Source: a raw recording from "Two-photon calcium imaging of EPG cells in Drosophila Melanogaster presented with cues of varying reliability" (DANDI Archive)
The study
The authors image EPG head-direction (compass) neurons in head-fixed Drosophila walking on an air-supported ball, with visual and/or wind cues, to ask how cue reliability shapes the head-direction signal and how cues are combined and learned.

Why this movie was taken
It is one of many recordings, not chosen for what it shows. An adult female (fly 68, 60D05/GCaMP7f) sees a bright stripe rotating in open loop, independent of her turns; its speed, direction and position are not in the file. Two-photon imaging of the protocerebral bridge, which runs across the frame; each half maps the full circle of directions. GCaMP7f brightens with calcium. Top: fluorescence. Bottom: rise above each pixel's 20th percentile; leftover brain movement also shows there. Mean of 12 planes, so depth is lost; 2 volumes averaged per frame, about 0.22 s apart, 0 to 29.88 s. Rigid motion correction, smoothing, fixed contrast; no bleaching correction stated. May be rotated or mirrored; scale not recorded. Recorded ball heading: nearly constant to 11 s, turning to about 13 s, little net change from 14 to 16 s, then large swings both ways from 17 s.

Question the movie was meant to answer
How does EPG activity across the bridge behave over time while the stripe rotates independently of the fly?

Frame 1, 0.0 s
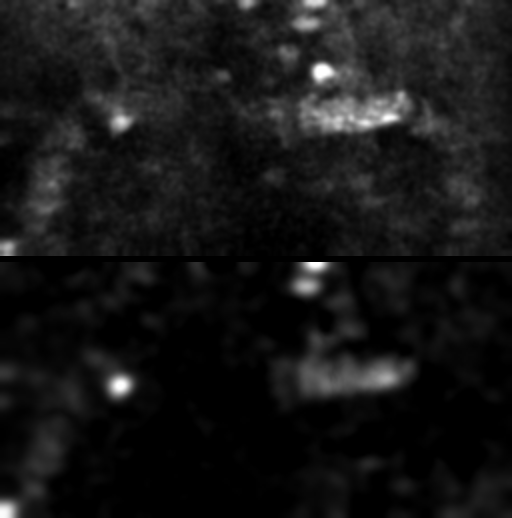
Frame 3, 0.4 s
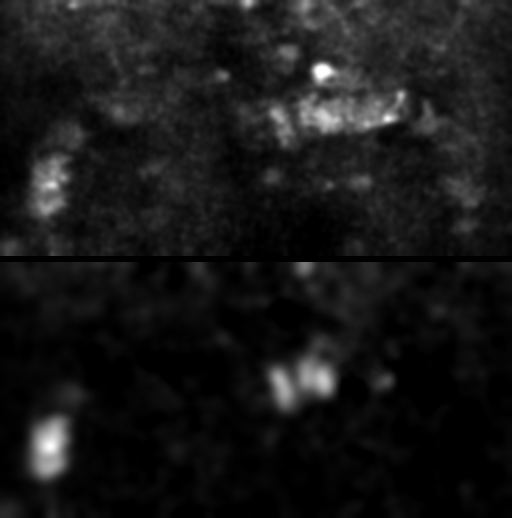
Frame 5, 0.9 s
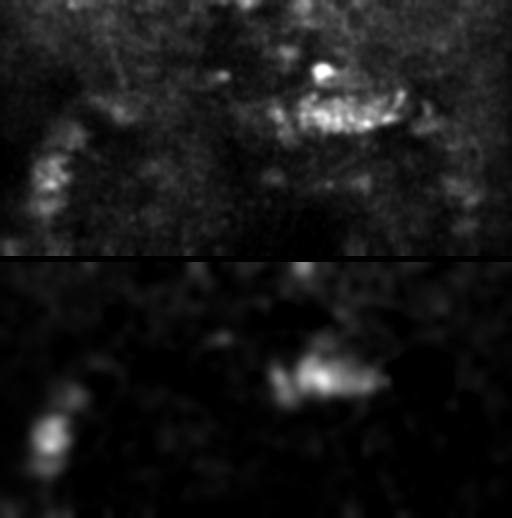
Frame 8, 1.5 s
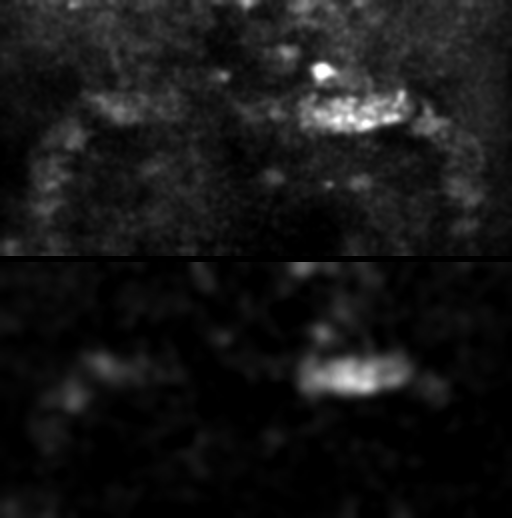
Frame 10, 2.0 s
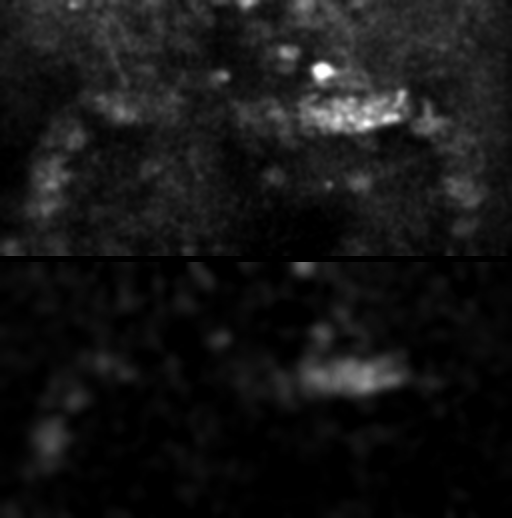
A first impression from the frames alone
Intermittent entrainment: the bump is pulled every cycle but only sometimes completes the circle. Seen: most cycles are an advance followed by a return, with complete one-way circuits at about 15.3 to 17.4 s and 18.8 to 20.9 s. The rhythm continues through steady heading and through large ball swings. Established: ring neurons can drag the bump through inhibition. Inference: this resembles an oscillator driven just beyond its locking range, with slips in most cycles and occasional capture. The movie could therefore sit at the speed limit of visual control. The stripe as driver is not shown here.

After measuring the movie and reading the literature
Fast stripe rocks the fly's compass, occasionally spins it
In one recording, while a bright stripe probably circled the fly about once every 1.9 seconds, the fly's compass signal was tugged on every lap but in most laps came back to where it had been, and at least once it travelled cleanly all the way round.

The stripe's log is missing and only one movie per fly and speed was available, so the driver is inferred and a speed limit cannot be tested here.

What is seen is firm. Activity of the compass neurons forms a bump that rocks every 1.90 s for the whole clip. Of 15 laps, 11 end within 47 degrees of where they began and 4 wind about one turn, two of those through steps of ambiguous direction; other cut points give a less clean split. In the first eight seconds, with the ball nearly still, the bump swings about 74 degrees and drifts only 6 per lap over three fitted laps. One full circuit is clean (18.8 to 20.9 s), one passes through a very weak signal (15.3 to 17.4 s), and one nearly complete transit was missed by the first reader (8.3 to 10.0 s).

The stripe is the likely driver: periods in five open-loop movies are a constant 0.95 to 0.97 of laps at speeds listed in Methods, which makes this the 180 degrees per second block. When the bump relocates across the ring, its turning point shifts by nearly half a lap (two flies). A stripe that vanished or reversed at one fixed place would not do that.

The first reader's mechanism is only partly supported. A freely slipping bump should creep: in simulation, the largest rocking, 57 degrees, came with about 137 degrees of creep per lap. Something seems to hold or restore the bump. A model with a restoring pull removes the creep but rocks 37 to 61 degrees, less than seen here and well below the 114 degrees at 10.0 to 15.6 s. A fixed bump with a separate visual response circling over it is not excluded, and crossfading fits mid-jump frames slightly better.

Could processing have made this? Averaging planes cannot create a periodic pattern mirrored in both copies. Averaging two volumes blurs about 40 degrees of stripe motion, and with slow calcium decay it can blend two places. It therefore limits the later laps, where the route of return cannot be told, more than the first eight seconds.

Repetition is limited: clear in fly 66, probable in fly 62, weak in fly 65 at the same rate, and absent in the same fly with a slow stripe, which mostly tracks. Ball turning overlaps two transits but not the third.

The source paper ran this experiment for Extended Data Fig. 7, which I could not see. Its readable text reports variable following of cue shifts, not this rocking. Counting winding per lap against the stripe log across all speeds would decide.

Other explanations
Probabilities are rough and overlap.

1. Fixed bump plus a separate visual response circling with the stripe (about 25%). For: two-lobed frames (17.4-17.9, 21.2, 22.9 s) and mid-jump frames fitted better by crossfade than by a shifted bump (26 of 31 forward, 11 of 15 backward in the main movie; 6 of 7 and 13 of 13 in fly 66; 8 of 8 in fly 62; 1 of 1 in the slow movie). Against: the crossfade fit has more freedom, and calcium decay at 0.22 s frames also mimics it. It also predicts the moving reset time. Not excluded.

2. Free phase-slipping oscillator just beyond locking, the reader's version (about 10% in pure form). For: slow advance and faster return, occasional circuits, same fly tracking a slow stripe. Against: almost no creep in the first laps. The simulation assumed smooth, even coupling, so an uneven or speed-dependent version remains possible.

3. Stripe that reverses, jumps or is hidden at a fixed place (a few percent as full cause). For: Methods mention tape on the 'back' of the panorama and one removed panel. Against: reset time moves about 170 deg of stimulus phase with bump position. Partial occlusion could contribute.

4. Ball turning completes the circuits (about 10% as main cause). For: both circuits named by the reader overlap recorded ball turns of +520 and +953 deg. Against: 8.3-10.0 s transit with +8 deg; winding versus signed ball turn r 0.10-0.45 over 13-14 laps. The lap-to-lap correlation with |ball turn| reaches 0.70 for one cut and 0.00 for another. Assistance is untested.

5. Brain motion or brightness artefact: unlikely; the pattern is position-specific, mirrored in both copies and periodic.

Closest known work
Nearest, opened: PMC12321575, the source paper. Same: fly EPG bump that sometimes follows and sometimes ignores a displaced visual cue; same rotating-stripe experiment. Left as new, within the text I could read: the lap-by-lap description, namely a response on every lap with little net winding in most, and reset timing that moves with bump position.
PMC5440168, opened (passages): states that cue jumps can reset the EPG bump, citing Seelig and Jayaraman 2015 and Kim 2017; no open-loop rotation found in the passages returned.
PMC9286743, opened (passages): model ring attractor with visual input and noise-induced local minima, relevant to holding; concerns path integration.
PMC10060160, not opened (abstract opening only): drift and reorientation of mouse head-direction cells.
Searches for phase slip or speed limits of the fly compass found nothing closer, but the searchable set lacks key primary fly papers.

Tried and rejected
- Total turns: one unwrap gives about 950 and another about 1700 deg depending on normalisation, because of near-zero vectors; not reported as reliable.
- Standing versus travelling wave: ratios 1.34-1.96 here, 1.01-1.34 in fly 66; not decisive.
- Bump strength as trigger: r -0.41 to -0.46, partly forced because transits pass through weak-vector frames; walking: r with |ball turn| 0.00-0.70 by cut point. Too few laps.
- Ball record: sustained 600-970 deg/s may be a tracking fault; not relied on.
- Speed limit: the same fly differs between about 30 and 180 deg/s (one movie each, opposite bump direction); other flies already fall behind at about 60 and 90. Fly, direction and speed are confounded.
- Not run: fitting the additive and restoring models to the traces; reset timing in flies 62 and 65.

